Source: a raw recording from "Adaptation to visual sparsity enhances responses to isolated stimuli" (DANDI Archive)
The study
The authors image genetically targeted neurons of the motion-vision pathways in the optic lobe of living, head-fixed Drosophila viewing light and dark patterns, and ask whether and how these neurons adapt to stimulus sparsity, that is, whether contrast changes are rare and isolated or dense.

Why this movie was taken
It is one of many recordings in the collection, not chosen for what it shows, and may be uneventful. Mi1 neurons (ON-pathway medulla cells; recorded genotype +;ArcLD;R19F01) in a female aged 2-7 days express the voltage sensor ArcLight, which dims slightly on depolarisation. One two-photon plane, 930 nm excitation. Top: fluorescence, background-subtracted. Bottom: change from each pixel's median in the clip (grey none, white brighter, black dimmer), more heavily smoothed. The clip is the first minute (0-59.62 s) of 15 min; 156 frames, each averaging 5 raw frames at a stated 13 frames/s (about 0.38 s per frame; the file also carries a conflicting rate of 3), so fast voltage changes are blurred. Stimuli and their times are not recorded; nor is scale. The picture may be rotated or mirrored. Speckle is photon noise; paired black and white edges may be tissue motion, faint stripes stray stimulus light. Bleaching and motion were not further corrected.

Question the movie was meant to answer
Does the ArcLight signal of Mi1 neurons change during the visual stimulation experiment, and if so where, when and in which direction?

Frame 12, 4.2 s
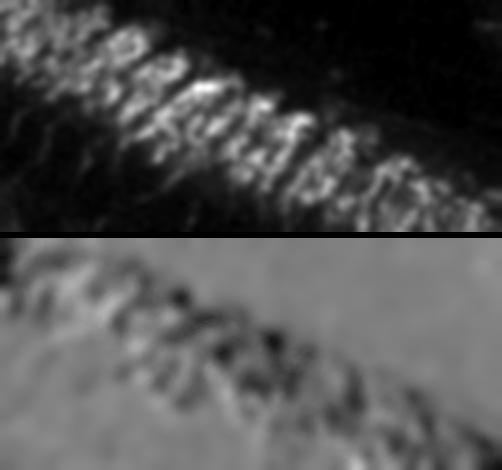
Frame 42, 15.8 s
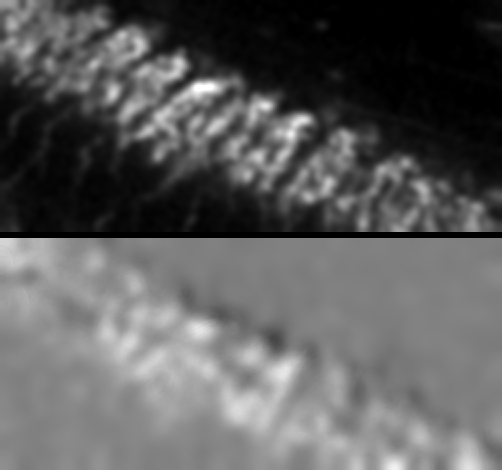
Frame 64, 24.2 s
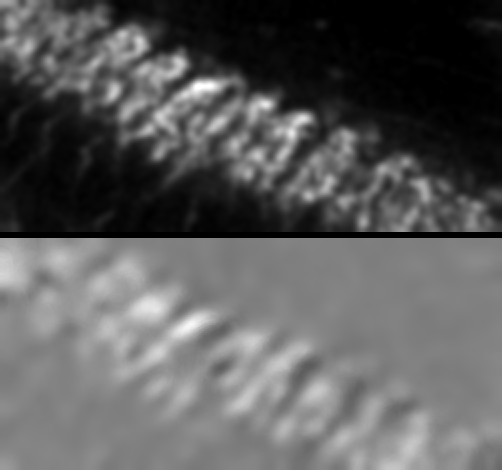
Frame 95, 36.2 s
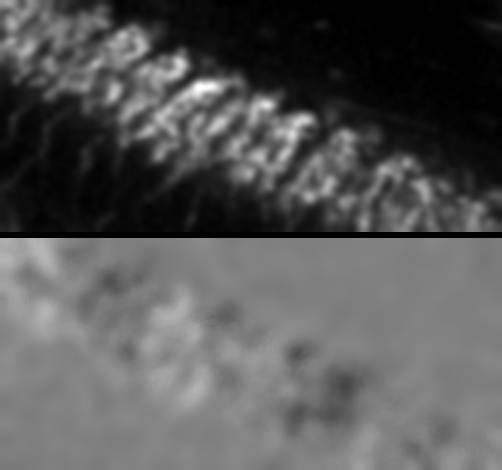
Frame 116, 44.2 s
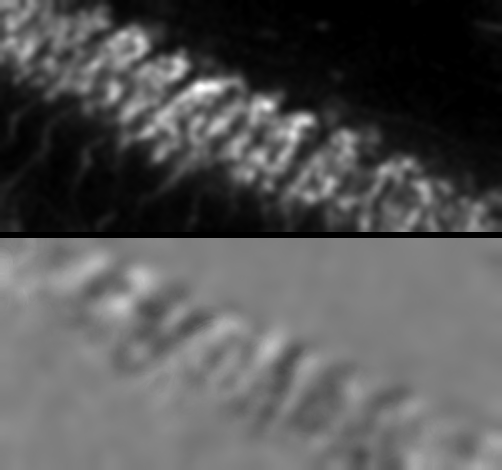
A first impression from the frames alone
Mi1 ArcLight alternates between two levels with a 4.07 s period for 14 cycles, with no loss of swing. In the frames the band is dimmer for about 2 s (e.g. 28.8, 33.8, 40.8, 45.8, 57.7 s) and brighter for about 2 s (e.g. 18.5, 24.2, 38.8, 47.7, 55.0 s), with a swing of about 4%. The lower part of the kymograph shows the same alternation, most clearly after about 28 s. Bleaching cannot produce repeated rises, and the small tissue shifts do not match the timing of the steps. ArcLight dims on depolarisation and Mi1 depolarises to light, so the dim halves are probably the lighter halves of a repeating stimulus (inference; no stimulus record). The undiminished swing shows no adaptation to this repetition at the frame averaging used.

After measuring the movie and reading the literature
Mi1 neurons follow a slow flashing light
In four of five flies, voltage-reporting Mi1 neurons dimmed by about 3-5% in every light half of a roughly four-second light-dark cycle (14 of 14 cycles in each fly), as expected for cells excited by light, while the fifth fly showed the light cycle but no such dimming.

What could not be tested comes first. There is no stimulus log, no voltage-insensitive control and only the first minute, so the cause is inferred. One of five ArcLight flies goes against the pattern.

Mi1 neurons are ON cells: light should depolarise them, and ArcLight should dim. In this movie the row of Mi1 arbors alternates between two brightness levels about 4% apart, about every 4.07 s from 4 s onward. The cycle explains 70% of the baseline-corrected signal; shuffled data never exceeded 17%. The change scales with fluorescence and survives removal of lateral tissue shifts.

The first reader could only guess which half was light. The preparers subtracted mean stray light but not the photon noise it brings. Noise in the unlabelled region switches between two levels with the same period, starting at 4 s, and is high when the arbors are dim: correlation -0.84. Taking this noise alone as the label, arbors are dimmer when lit in 14 of 14 cycles and 24 of 24 row segments. Three other flies also give 14 of 14 cycles, with 24, 24 and 20 of 24 segments. So the dim halves are very probably the lit halves.

Fly 16123866 has the stray-light cycle but no dimming: 4 of 14 cycles. Its baseline drifts strongly, and why it fails is unknown. It counts against a universal response, and also against the subtraction or the detector creating the dimming, although gain settings are not known.

No loss of swing is fair but limited. Over all 14 cycles the slope is +0.055 +- 0.127% per cycle in main. An edge-based measure suggested growth; it does not hold, and I withdraw it. None of the four responders declines significantly; one grows. A loss of about a quarter in main is not excluded. Nor does this bear on sparsity adaptation: a regular flash is one fixed stimulus.

Processing matters. Five-frame averaging hides fast transients and blurs edges, and the one-minute excerpt limits any statement on adaptation. Neither would create a 4 s cycle locked to noise, and the linear bottom panel shows the same change (-3.4%). Background subtraction is the step most able to mislead; proportionality to fluorescence argues against it.

The likeliest stimulus is a 2 s light, 2 s dark flash at the start of the recording; a patterned stimulus remains possible.

This is ordinary Mi1 physiology. PMC13211874 reports Mi1 calcium rising to full-field light, settling to a plateau and returning at light off. The source paper was unreachable. What remains is practical: stray-light noise can recover stimulus timing that the files omit.

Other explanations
1. Over-subtraction of stray light or detector gain drop (5%). For: locked to stray light. Against: dimming proportional to fluorescence in main and 16123824; in 16123866 a stray-noise step of 0.50 raw units (0.61 in main) comes with no dimming. This comparison is imperfect, since gain settings per movie are unknown.
2. Light-evoked motion or focus change (3%). For: shifts when lit are about 0.1 px in main (2-2.5 standard errors) and up to 0.5 px elsewhere, and sharpness changes in 16123824 and 16123766. Against: regression leaves -3.66% in main, -3.07 to -4.39% in the others; no sharpness change in main or 16123789. Axial motion was not measured directly.
3. Intrinsic rhythm (<1%). Against: same period and phase in four flies, locked to light.
4. Moving or patterned stimulus rather than full-field flash (25%, compatible with the main account). For: phase differs by up to 0.8 s along the row in main, and 4 of 24 segments in 16123789 do not dim. Against: transitions mostly simultaneous.

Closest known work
Nearest: PMC13211874 (opened). Mi1 GCaMP6f under 5 s full-field ON/OFF flashes rises transiently at light onset, falls to a sustained plateau and returns to baseline at light off. Same cell, sign and plateau; differs in calcium rather than voltage, and 5 s rather than 2 s halves. Left as new: essentially nothing biological, only the voltage readout in these clips and the recovery of stimulus timing from stray-light noise. PMC11450186 (opened): periodic full-field flashes, shown for Dm12, not Mi1. PMC7485980 (opened): ArcLight in T1 with serotonin, no Mi1 flashes. PMC8371135 (opened): lists Mi1 as a central T4 input; no matching Mi1 voltage data in the passages read. PMC13643278 (opened): no mention of Mi1, ArcLight or flash. From memory, not checked: earlier electrophysiology and voltage imaging report Mi1 depolarising to light.

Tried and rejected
Xy shift at 4.07 s (R2 0.05 in main). Sharpness change (none in main). Additive offset. Travelling wave along the row: irregular in main, absent in 16123824. Mean background as light readout: nearly removed by subtraction in main (R2 0.12). Growth of swing in main: appeared in one measure, gone when all 14 cycles are scored; withdrawn. GCaMP movie as a polarity check: arbors are 6% brighter when background noise is high, 14 of 14 windows, which fits an ON cell but equally fits noise from leaked fluorescence, and no 4 s cycle is present, so not used.

